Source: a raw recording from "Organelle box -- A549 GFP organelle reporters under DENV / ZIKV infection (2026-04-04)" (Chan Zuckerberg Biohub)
The recording: live A549 human lung adenocarcinoma cells carrying GFP-tagged GOLGA2, in a well given Zika virus (well B3). Left panel: GOLGA2-GFP, a marker for the Golgi apparatus, shown as the archive's maximum projection, which may not span the whole cell depth. Right panel: label-free phase of the same field, one plane, reconstructed from brightfield. Spinning-disk confocal; 0.352 µm per pixel. Five frames, at 0, 6, 12, 18 and 24 h after the first frame; filming began a few hours after virus was added, exact delay and dose not given. No channel reports which cells are infected. Cells can move, divide or detach unseen between frames. Fluorescence is reduced in size and shown at gamma 0.7 with fixed contrast, so the brightest parts can saturate; bleaching, drift and focus are not corrected.

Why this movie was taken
It is one of many fields in a collection following several organelle markers in uninfected, Dengue-infected and Zika-infected wells. This marker has 18 fields per condition, over two wells each; fields of one well may overlap and are not independent replicates. The field was not chosen for what it shows and may be uneventful.

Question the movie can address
What do the Golgi marker's distribution and brightness, and the cells' shape and number, do over 24 h in a Zika-exposed well, if anything?

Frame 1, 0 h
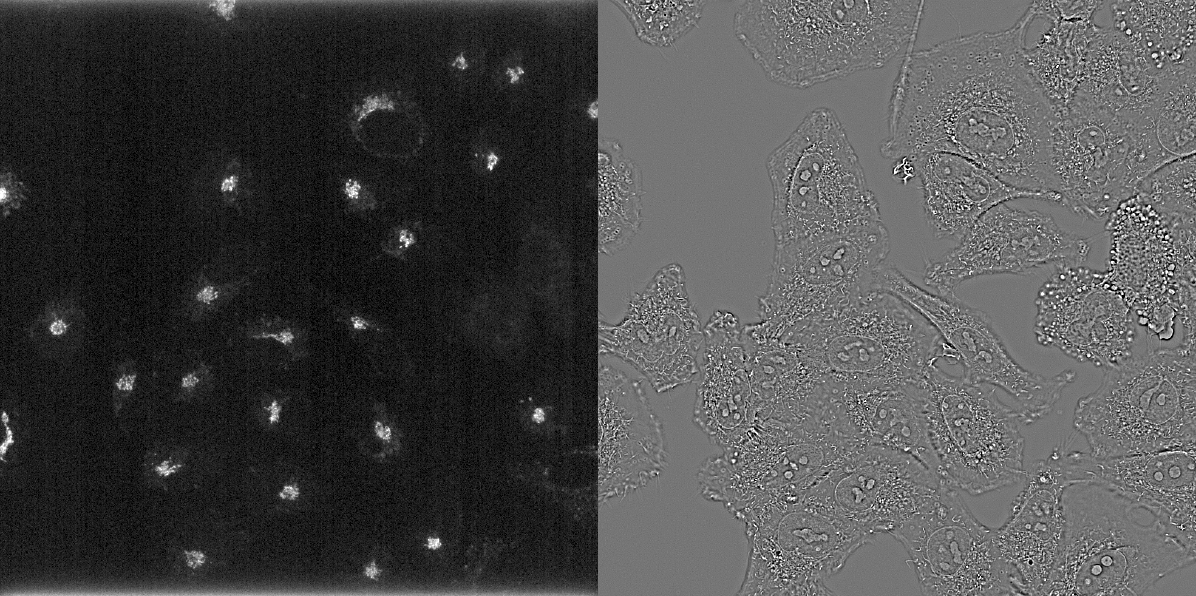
These A549 cells form a loose epithelial sheet with open borders, and each builds its secretory pathway around a Golgi ribbon. GOLGA2 (GM130) is a matrix protein on the cis face, where cargo arrives from the ER; it helps tether incoming vesicles and link stacks, while dynein gathers them along microtubules near the centrosome. Zika depends on this route: in other work, its RNA replicates on remodelled ER membranes, and new particles mature as they pass through the Golgi. The experiment asks whether exposure disperses, compacts or dims this organelle over a day, and whether cells are lost.

At this first time point, already hours after virus addition, most cells keep one compact Golgi beside the nucleus, resolved as tightly packed puncta and short ribbons. One cluster rings a darker centre, possibly the centrosomal region. Shape varies: a very large, spread cell carries a broader Golgi cap with faint signal around its nucleus. Most cells are flat, with clear nuclei and nucleoli, but two neighbours on the right are crowded with coarse granules or vesicles and show only faint, diffuse GOLGA2. They may be stressed or dying, or weak expressors; infection cannot be assigned, and this frame is not an uninfected baseline.

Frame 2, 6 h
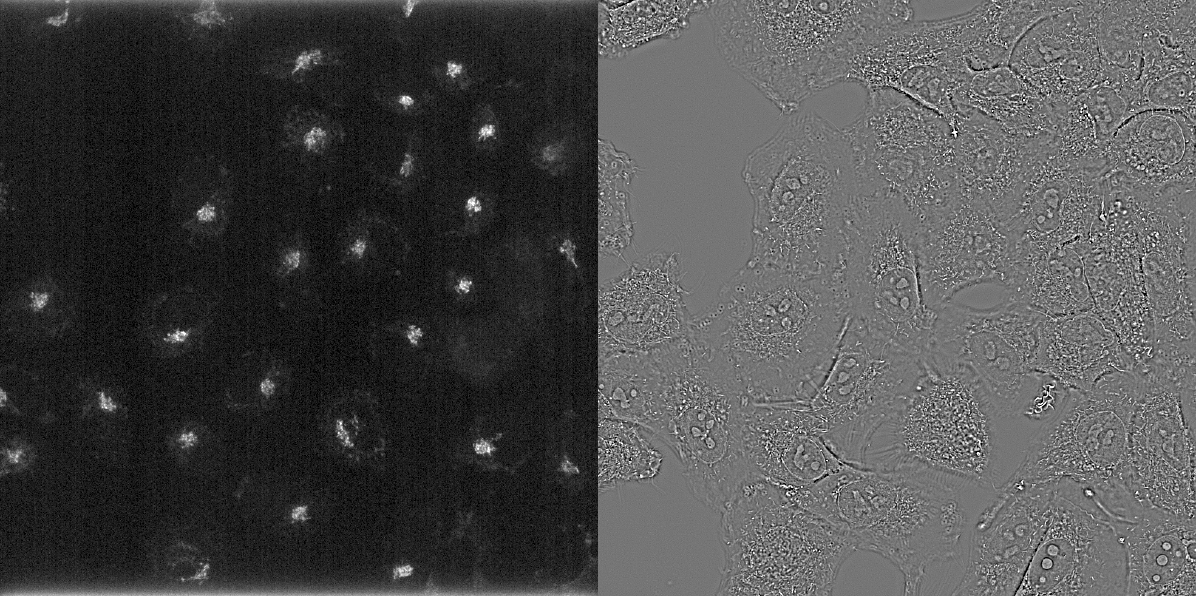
The sheet is rearranging and filling in, while its cells mostly keep their Golgi assembled. Most cells still hold one tight juxtanuclear GOLGA2 cluster, so cis-Golgi organisation has survived these hours. Roughly 30 clusters are now visible against about 25, and cells abut more closely on the right. Migration into the field or unseen divisions could explain this; net cell loss is not evident.

One cell in the lower centre stands out: it is domed and densely granular, its nucleus is obscured, and its Golgi has opened into two arms with scattered puncta. It may be loosening its ribbon before mitosis, as other cells do in G2, or responding to stress or infection; one time point cannot decide.

Where the two coarse-granular cells lay, flatter cells now sit over the same diffuse, nearly Golgi-free haze. If they are the same cells, they have probably recovered rather than died, which favours weak expression as the reason for their dim GOLGA2.

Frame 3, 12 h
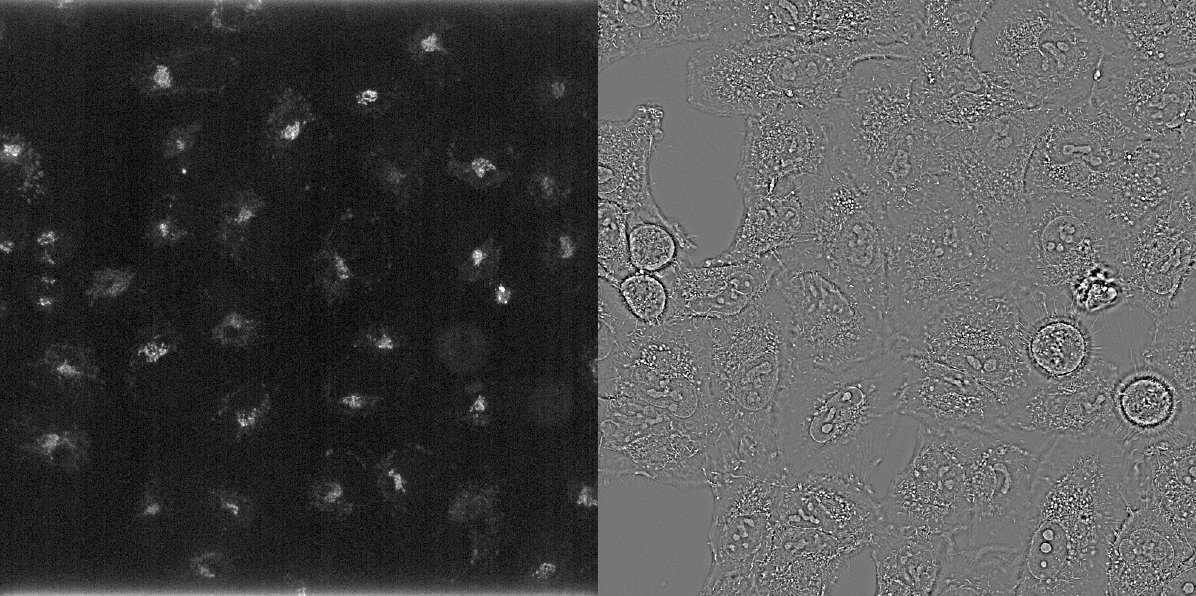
The population is still dividing, while many interphase cells have loosened their Golgi. On the left, two rounded, touching cells look like daughters in late division: each carries two GOLGA2 clusters, on its inner and outer sides. In other mammalian cells, the Golgi reassembles this way in telophase, near the spindle pole and near the midbody. This pair shows that at least some exposed cells can rebuild it.

Two more round cells with retraction fibres on the right show only smooth, diffuse GOLGA2. They may be mitotic, but they lie near the earlier Golgi-free cells and lack the bright dots that a rounded cell keeps in an uninfected field of this experiment, so they are probably those weak expressors rounding up. A shrunken, blebbed body beside them, with a bright GFP clump, is probably a dead cell.

Among flat cells, bright compact clusters have become the minority: about 10 of 34, against 20 of 24 six hours earlier. The rest are dimmer, lacy or bent into arcs, and one lies in the notch of a bean-shaped nucleus. Two uninfected fields keep most clusters bright and compact at this time, so bleaching alone is an unlikely cause. Zika expands GM130 staining in other cell lines (PMC8648732), but post-mitotic reassembly or stress could contribute.

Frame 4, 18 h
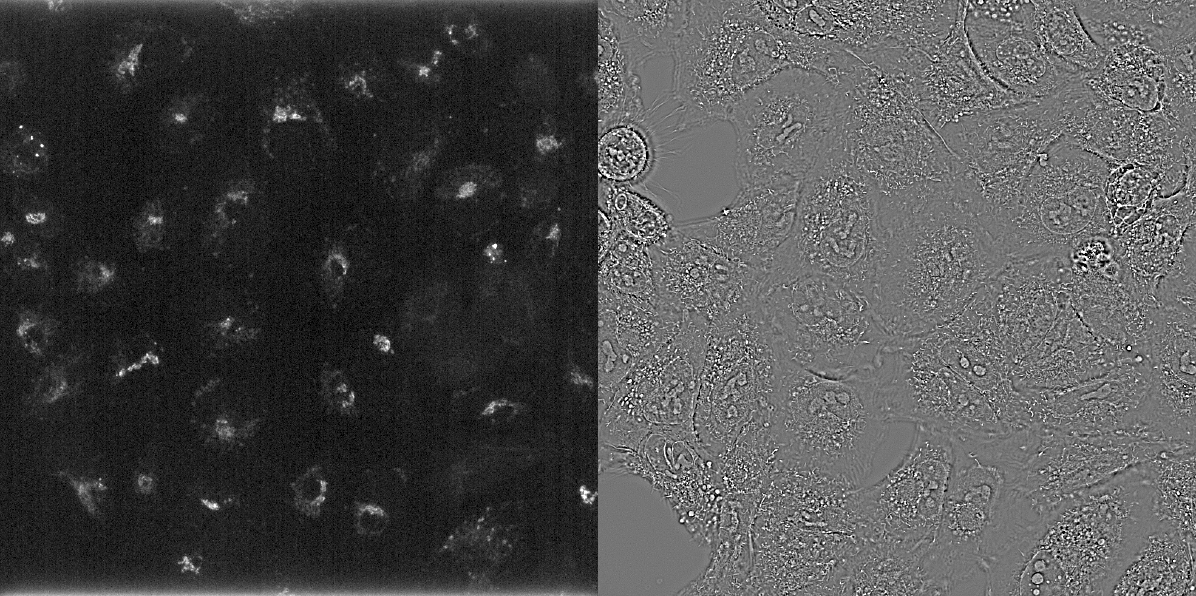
The sheet keeps dividing and closing its gaps, while Golgi architecture becomes more varied rather than failing everywhere. The left-hand pair has begun to respread. The upper presumed daughter now has one compact GOLGA2 cluster where it had two, consistent with post-mitotic ribbon reassembly; the lower has only a looser, dimmer group of puncta. Just above, a cell has rounded up on retraction fibres. Its Golgi is now haze plus a few bright dots, as expected if mitotic kinases have vesiculated it, though stress could look similar.

The two round, diffuse cells on the right are gone as such. Flat cells occupy that area with broad haze and no clear Golgi, so they probably respread, perhaps after division. Haze persisting in flat cells favours weak expression over mitotic dispersal. The dead body remains.

Several interphase Golgi now form arcs or rings beside the nucleus, not around it. In at least two cells the Golgi borders a round, granule-rimmed zone whose inner part is about 8-9 µm wide; another Golgi is stretched into a line. In Zika-infected astrocytoma cells, viral factories form compact juxtanuclear toroids with Golgi at their core and surface (PMC8699624). These zones could be such factories, but no viral marker shows it, and crowding or the cell cycle can also reshape ribbons. A granular cell at lower right has brighter scattered puncta; its round pale bodies are nucleoli seen since the first frame, and its GOLGA2 was already weak and spread out then.

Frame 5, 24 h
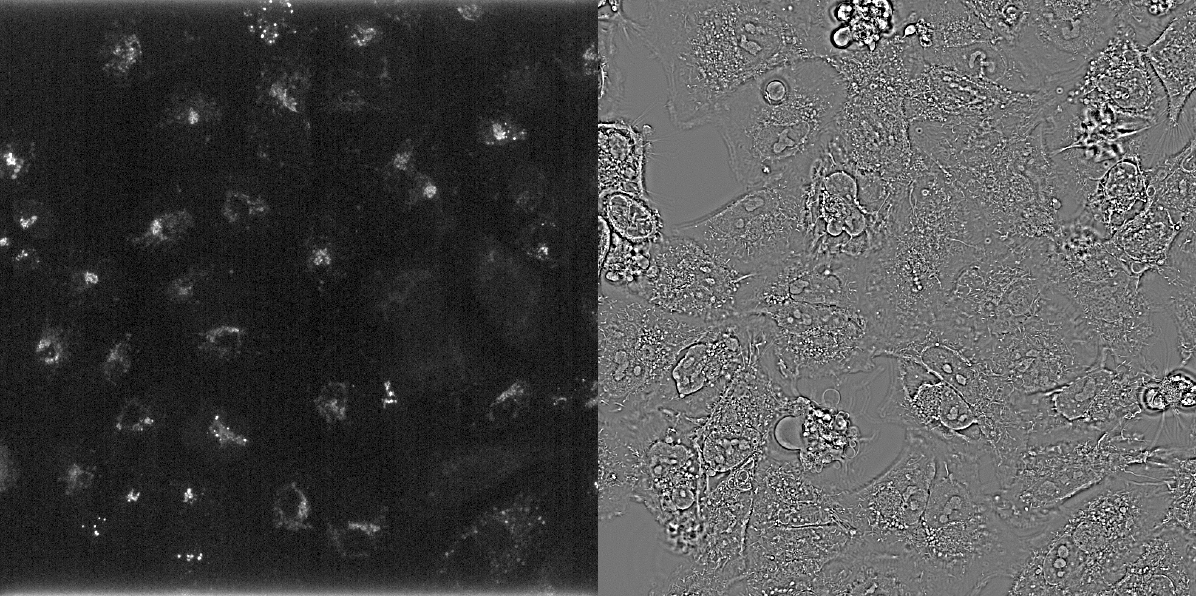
Cell damage is now evident in several places, although many cells still keep a perinuclear Golgi. Near the centre, a flat cell with a clear nucleus at 18 h has apparently become a shrunken, blebbing body in an opened gap; its broad GOLGA2 cluster is now a short group of bright puncta. This suggests cell death with Golgi fragmentation, by apoptosis or another route. Newly blebbed or crumpled bodies with bright GOLGA2 also lie at the top edge, upper right, right edge and lower left. The site of the lower presumed daughter on the left is blebbed too, with only broken puncta. Another flat cell has swollen into large clear domes around a dim Golgi. Gap closure has stalled.

Not every cell declines. The cell that was round at the left at 18 h has partly flattened and again holds a bright Golgi cluster, consistent with recovery from mitosis. Golgi elsewhere range from tight clusters to arcs and rings, some still beside granule-rimmed juxtanuclear zones and indented nuclei. The granular lower-right cell keeps scattered puncta. The broad haze persists in flat cells, again favouring weak expression.

Two uninfected fields of this experiment show mostly compact Golgi and little or no blebbing at this time, which makes ordinary turnover, crowding or phototoxicity weaker explanations. Zika infection is therefore plausible, but no marker identifies infected cells, and wild-type A549 cells largely resisted Zika-induced death in one low-dose study (PMC7349056).

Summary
In A549 cells, a cis-Golgi ribbon marked by GOLGA2 receives ER cargo. Tethering proteins and dynein keep it near the nucleus, and mitosis temporarily dismantles it. At 0 and 6 h most cells held one tight cluster while the sheet filled in. At 12 h a likely pair of daughters carried two clusters each, whereas many flat cells had dimmer, lacier Golgi. By 18 h the presumed daughters were respreading, one with a single compact cluster and the other with looser puncta; another cell had rounded up with hazy GOLGA2 and bright dots, and by 24 h it had a Golgi cluster again. From 18 h some interphase Golgi formed arcs, rings or lines, several beside the nucleus around a granule-rimmed zone. The sheet was then nearly continuous. At 24 h a central cell that had been flat was shrunken and blebbing, with its Golgi reduced to bright puncta, and blebbed bodies had appeared at about five other sites. Division and Golgi reassembly therefore continued in an exposed population that later showed clear damage. Cells were followed by position across 6 h gaps, so individual histories are tentative.

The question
The movie answers this largely for description, not for cause. Bright compact GOLGA2 clusters fall from 20 of 21 at 0 h and 20 of 24 at 6 h to 10 of 34 at 12 h and 8 of 38 at 24 h, replaced by dim, lacy, ring-like or scattered Golgi. Median light per cluster drops by about 45%. Other Zika fields examined, one from the same well and one from another, show the same trend. Two uninfected fields still have 16 of 19 and 32 of 50 bright compact clusters at 24 h and lose about 13% and 29% of light per cluster, so bleaching explains only part of the dimming. Cluster number rises, steeply up to 12 h and then little, but loosened Golgi can be counted twice, and migration and division cannot be separated. Open area shrinks from about 25% to 6% by 18 h and then stays level. Shapes are mostly flat until 18 h, apart from rounded cells and a dead body from 12 h; blebbing is clearest at 24 h, without obvious collapse of the sheet, and is scarce in the uninfected fields. The contrast favours an effect of virus exposure. It does not prove infection of any cell: there is no infection marker, fields differ in density, and only a few were compared. A Dengue field also dims and shows blebbing, so the response need not be specific to Zika.

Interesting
1. Some cells at the right show GOLGA2 haze without a clear Golgi at every time point, probably including the two rounded at 12 h. Similar dim cells occur in an uninfected field, so infection is not needed to explain them; a weakly expressing or mislocalising subclone, or autofluorescence, remains possible. I am fairly confident in the haze, less in cell identity. Test with endogenous GM130 and a second Golgi marker, plus lineage tracking.

2. Several Golgi rings or arcs at 18 and 24 h border a round zone, about 8-9 µm wide inside, beside a nucleus that is sometimes indented. In Zika-infected astrocytoma cells, viral factories are juxtanuclear toroids that bend the nucleus, with Golgi at their core and surface (PMC8699624). That match makes a viral factory a good hypothesis, still unproven in these cells. Confidence is good for shape and position, moderate for cause. Test with double-stranded RNA or envelope staining plus pericentrin, against uninfected cells of equal density.

3. Blebbed bodies hold condensed, bright GOLGA2 dots (12-24 h). Several golgins are caspase substrates in other cells (PMC4635215), so this may be Golgi breakdown during death, or concentration of GFP by shrinkage. Confidence is moderate. Test with a caspase reporter and inhibitor, imaging every few minutes to learn whether fragmentation precedes blebbing.

